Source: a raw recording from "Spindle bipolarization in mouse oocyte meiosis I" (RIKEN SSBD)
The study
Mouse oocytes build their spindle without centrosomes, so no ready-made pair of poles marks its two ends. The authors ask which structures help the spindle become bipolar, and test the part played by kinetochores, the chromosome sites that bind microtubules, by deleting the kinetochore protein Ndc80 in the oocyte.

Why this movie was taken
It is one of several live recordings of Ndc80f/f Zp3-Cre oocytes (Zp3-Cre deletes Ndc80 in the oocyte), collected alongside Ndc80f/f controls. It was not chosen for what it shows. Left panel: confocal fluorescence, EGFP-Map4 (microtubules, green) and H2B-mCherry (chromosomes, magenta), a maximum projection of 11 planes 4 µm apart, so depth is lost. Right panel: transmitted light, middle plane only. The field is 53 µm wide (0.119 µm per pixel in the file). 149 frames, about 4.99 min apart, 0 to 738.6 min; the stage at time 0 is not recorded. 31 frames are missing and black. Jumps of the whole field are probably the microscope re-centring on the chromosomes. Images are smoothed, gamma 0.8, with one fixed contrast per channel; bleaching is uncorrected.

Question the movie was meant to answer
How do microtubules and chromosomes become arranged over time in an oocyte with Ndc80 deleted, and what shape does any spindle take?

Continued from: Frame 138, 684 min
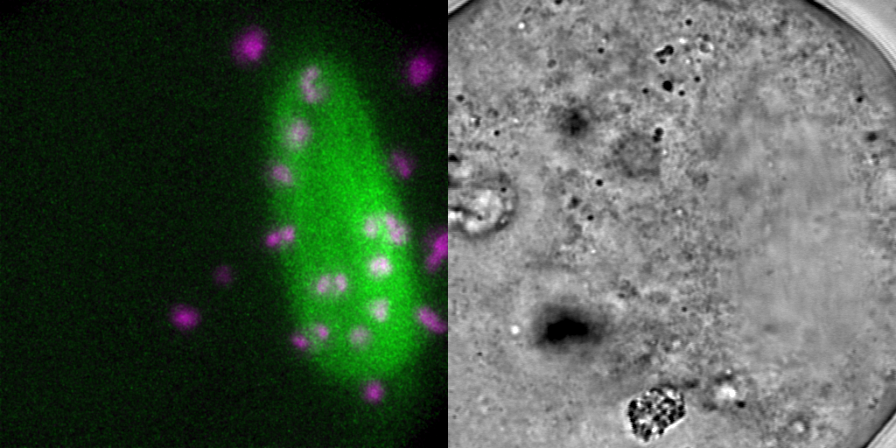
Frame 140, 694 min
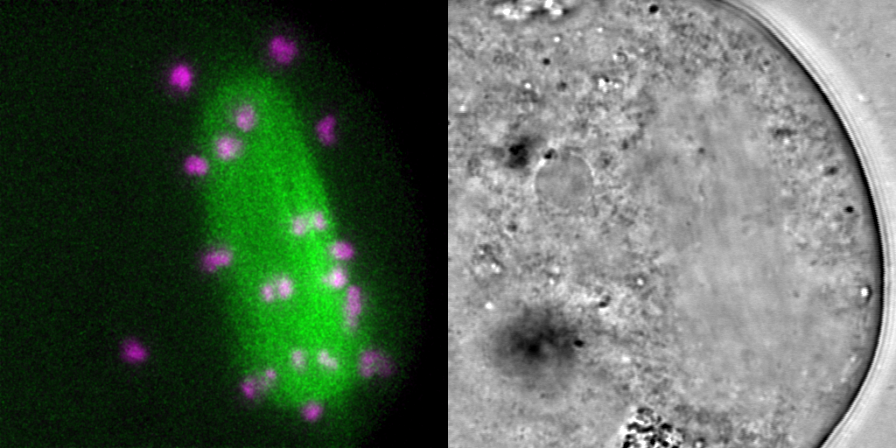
The oocyte keeps its long spindle for ten more minutes, still with no anaphase and with chromosomes still passing between its edge and the cytoplasm. Map4 stays close to 40 µm long with unequal ends, so microtubule sliding and bundling have probably reached a near-steady length.

On the margin-facing flank, an elongated clump now meets the Map4 edge; it is probably one that lay about 3 µm outside at 684 min, although two similar neighbours make its identity uncertain. On the opposite flank, a clump that overlapped the edge now sits largely outside. This fits lateral or arm contacts that form and fail without Ndc80, though rolling in depth could contribute.

A paired body near the middle keeps its lobes about 2.2 µm apart and crosswise to the spindle, so its halves are not being pulled toward opposite ends. The oocyte margin now in view is smooth, with no furrow beside the spindle.

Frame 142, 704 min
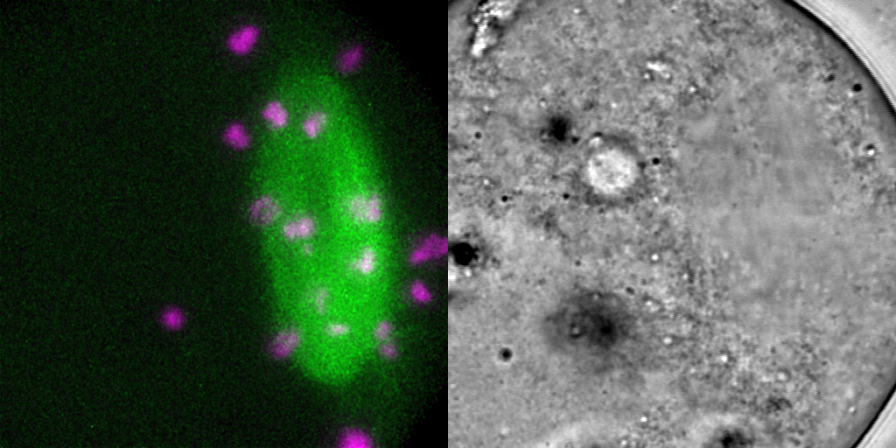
The oocyte's spindle persists but starts to shorten, and chromosomes go on being reshuffled, some lost at the flank as others shift inside. The Map4 body goes from about 40 to 37 µm between 694 and 704 min, so microtubule sliding still maintains the axis but no longer the full length; a small tilt could add to this.

On the margin-facing flank, the contact noted at 694 min does not last: the elongated clump leaves the Map4 edge by 699 min and its centre lies about 4 to 5 µm outside by 704 min, beside a second detached clump. A bright chromatin clump also comes into view about 6 µm beyond the blunt pole, with no visible Map4 around it. Without Ndc80, lateral or arm contacts probably give way easily.

Inside, the crosswise pair moves steadily about 5 µm closer to the tapered end, drawing almost level with bodies on both flanks. Chromokinesins could drive this without Ndc80, but this loose row is not a plate, because others remain along the spindle's length. The blunt pole now ends in a rounded Map4 cap with chromosomes set back inside; one may have moved inward from the tip. The transmitted-light focus shifts, so rolling or tilt may contribute. No anaphase is visible.

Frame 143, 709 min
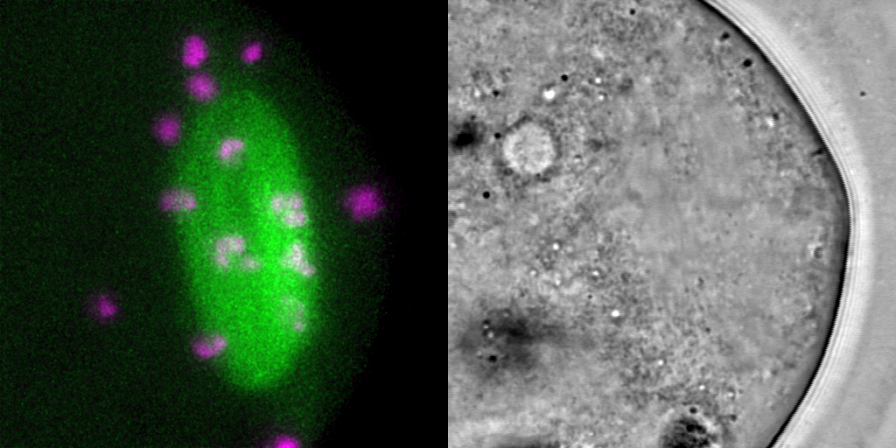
The oocyte's spindle shortens slightly as chromosomes keep entering and leaving it, so the long axis persists without becoming a stable bipolar metaphase. The Map4 body goes from about 37 to 35 µm, mostly because the tapered end draws back and becomes rounder. A chromosome that lay inside that end is probably the one now about 1 µm beyond it, beside other outliers; local microtubule loss could have exposed it as much as its own movement. One step this small may also be tilt.

Inside, the small bodies near the blunt cap are no longer distinct, while several clumps sit around mid-spindle and the crosswise pair now has a third lobe. This may be loose, motor-driven congression, but clumps remain on both flanks and nearer each end, so it is not a plate.

On the margin-facing side, the two detached clumps appear as one broader body farther along the flank, either joined or overlapping in depth. No anaphase or furrow is visible.

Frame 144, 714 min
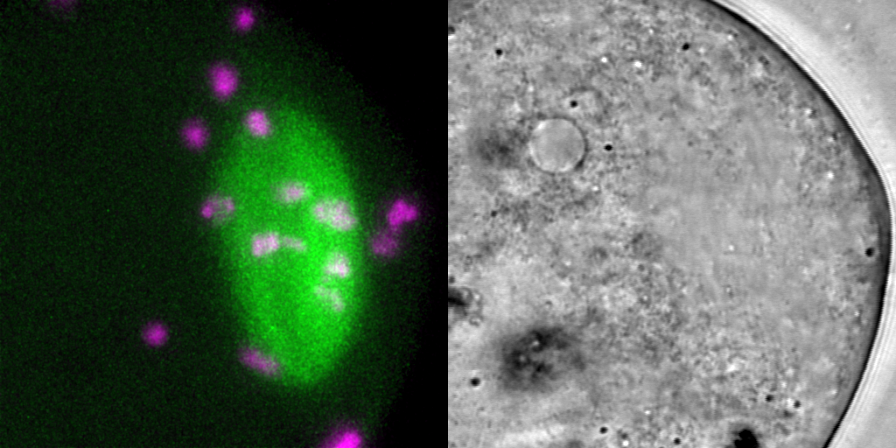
The oocyte's chromosomes gather loosely toward mid-spindle as the spindle becomes slightly shorter and wider, giving the closest approach to congression in this late phase, but still no plate. The Map4 body shortens from about 36 to 34 µm, while the axial spread of chromosomes inside falls from about 20 to 12-13 µm. Such unequal shrinkage is hard to explain by tilt alone. The body nearest the tapered end probably moves inward to the group on the margin-facing flank, and a body from the blunt side also closes in. Chromokinesins or lateral contacts could do this without Ndc80, although identities are insecure at this spacing.

A clump just beyond the tapered end probably overlaps Map4 again, so the loss seen at 709 min was not lasting. The broad margin-facing body resolves into two clumps about 4 µm apart, so overlap in depth, not joining, is the likelier earlier explanation. Several chromosomes remain outside, with no anaphase or furrow visible.

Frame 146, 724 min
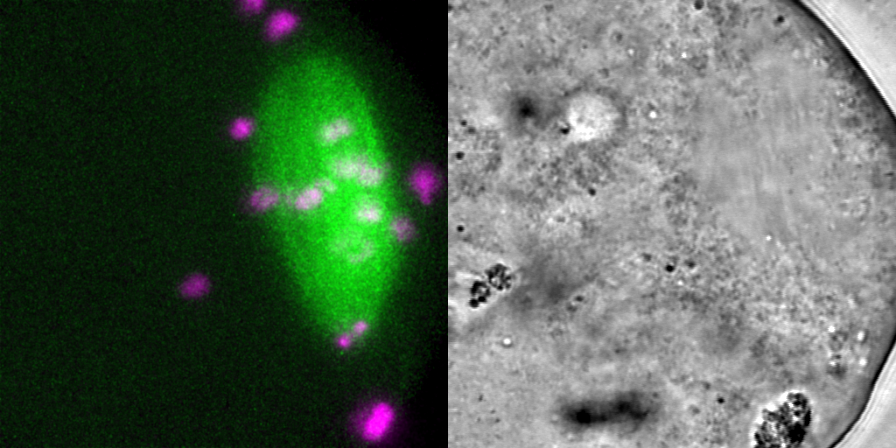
The oocyte's spindle keeps its length but reshapes one end, while several chromosomes form a loose row across its middle. The Map4 body stays near 34 to 35 µm, but the formerly blunt pole narrows progressively, and the two-lobed chromosome on its flank comes to sit at the tip. Microtubule bundling probably gathers this end, though rolling in depth could bring the chromosome there.

The clump on the flank facing the oocyte interior shifts along the axis by about 4 to 5 µm relative to its inner neighbour, drawing level with it. Chromokinesins or lateral contacts could drive this congression without Ndc80. The inner chromosomes still spread over about 14 µm along the axis, so this is not a plate.

On the margin-facing side, one detached clump closes a gap of about 2.6 µm to reach the Map4 edge; its neighbour stays out. The clump overlapping the opposite end is no longer visible there by 724 min, so contact there was probably lost again. No anaphase is visible.

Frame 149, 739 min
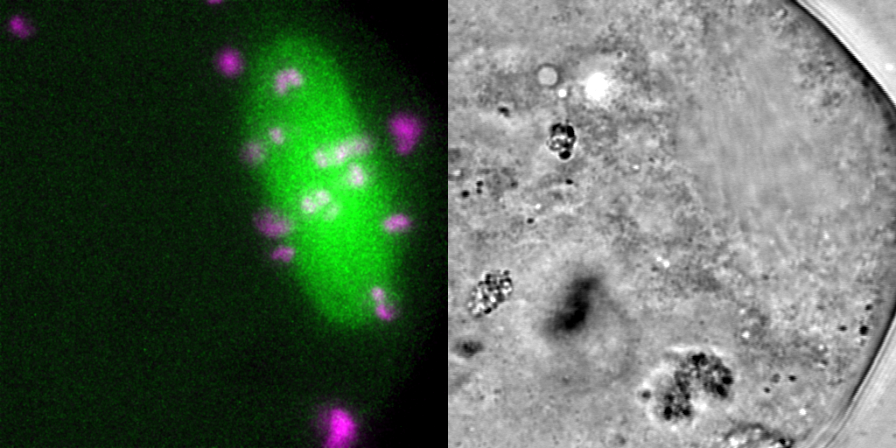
The oocyte ends the recording with a long spindle but no plate, and its loose mid-spindle row is already opening. A chromosome within the Map4 body moves steadily toward one end, from about 5 to 10 µm from the central group, so the recent congression is not held. Without Ndc80, motor forces on the arms probably move each chromosome without fixing it at a balanced position.

Capture still works: the outlier on the interior-facing side crosses a gap of about 12 µm to reach the Map4 edge, mostly between 729 and 739 min, and ends about 4 µm from an edge clump. Lateral microtubule contacts could pull it in, though rolling may contribute. Two small bodies first seen at 734 min may likewise have turned into view.

The end that had narrowed becomes blunt again, with its two-lobed chromosome back on the flank, so pole focusing was temporary. Length remains near 35 µm; several clumps stay outside, and no anaphase is visible.

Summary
Without centrosomes, a mouse oocyte must sort microtubules from MTOCs and around chromatin into two poles. Here the nucleus was intact at 0 min and gone by 15 min. Map4 gathered into one mass by 30 min, but chromosomes scattered from about 35 min, to its edge or well beyond it. From 95 to 364 min the mass sent out arms toward chromatin and became multipolar (319 to 364 min), then collapsed into one tapered body by 384 min. From 389 to 414 min a furrow indented and then spanned the oocyte, without two chromosome sets, probably an early exit from meiosis I. Microtubules regrew by 444 min as chromosomes dispersed again. The mass was round at 494 min, oval at 509 min, one-sided by 559 min, and a spindle roughly 35 µm long by 619 min, probably that of meiosis II. It reached about 40 µm near 674 to 694 min, shortened again to about 35 µm, and lasted to 739 min, while chromosomes kept entering and leaving it. Motor sliding probably elongated it, and weak arm or lateral contacts probably moved chromosomes without holding them.

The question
The movie answers in part, and the answer differs by phase. Before the furrow, microtubules never settle into two poles: they pass through ball, one-armed and multi-armed forms (30, 110, 319 to 364 min), with chromosomes at or beyond the edge. After it, a ball again forms and becomes a long spindle with two unequal, changeable ends (619 to 739 min). This fits other work in mouse oocytes, where bipolarization needs Ndc80 in meiosis I but does not rely on kinetochores in meiosis II (PMC12214816). Chromosomes never form a plate; the loose row at 714 to 724 min opens by 739 min, with several outside. In the same dataset, a control has a two-ended spindle with chromosomes across it by about 282 min and separates two sets near 510 min, an oocyte given back full-length Ndc80 forms a plate, and a second Ndc80-deleted oocyte repeats the scattering, early furrowing and late spindle. Single examples support a role for Ndc80 but give no frequencies, and projection, limited depth and missing frames limit tracking.

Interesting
1. A furrow deepens from 384 min, spans the oocyte at 399 to 414 min without chromosome separation, then microtubules regrow. Confidence is fairly high that it is real furrowing, because it advances stepwise and a second Ndc80-deleted oocyte does the same. Its outcome is uncertain: the later margin curves like that of a nearly full-sized cell, so regression or loss of a smaller lobe is likelier than an equal split. Whole-oocyte imaging with membrane and cyclin B1 reporters would test it.

2. A few large clumps become roughly twenty bodies by 684 min, many bilobed. If meiosis I ended without segregation, these could be bivalents that never separated, or homologues whose partners are elsewhere. The loosening is fairly secure, but their identity is not, and chromatin moves in and out of the imaged depth. Chromosome spreads or kinetochore counts after the recording would distinguish them.

3. Six outlying clumps show no visible Map4 halo at 474 min, yet separate faint Map4 patches appear at 484 min, beside a blurred chromatin clump, and at 509 min. Nucleating factors may be concentrated in the main mass, with small amounts elsewhere. Confidence is moderate that halos are weak, and low for the cause, since Map4 may miss sparse microtubules. Imaging MTOCs (pericentrin) with EB3, and perturbing RanGTP, would test this.

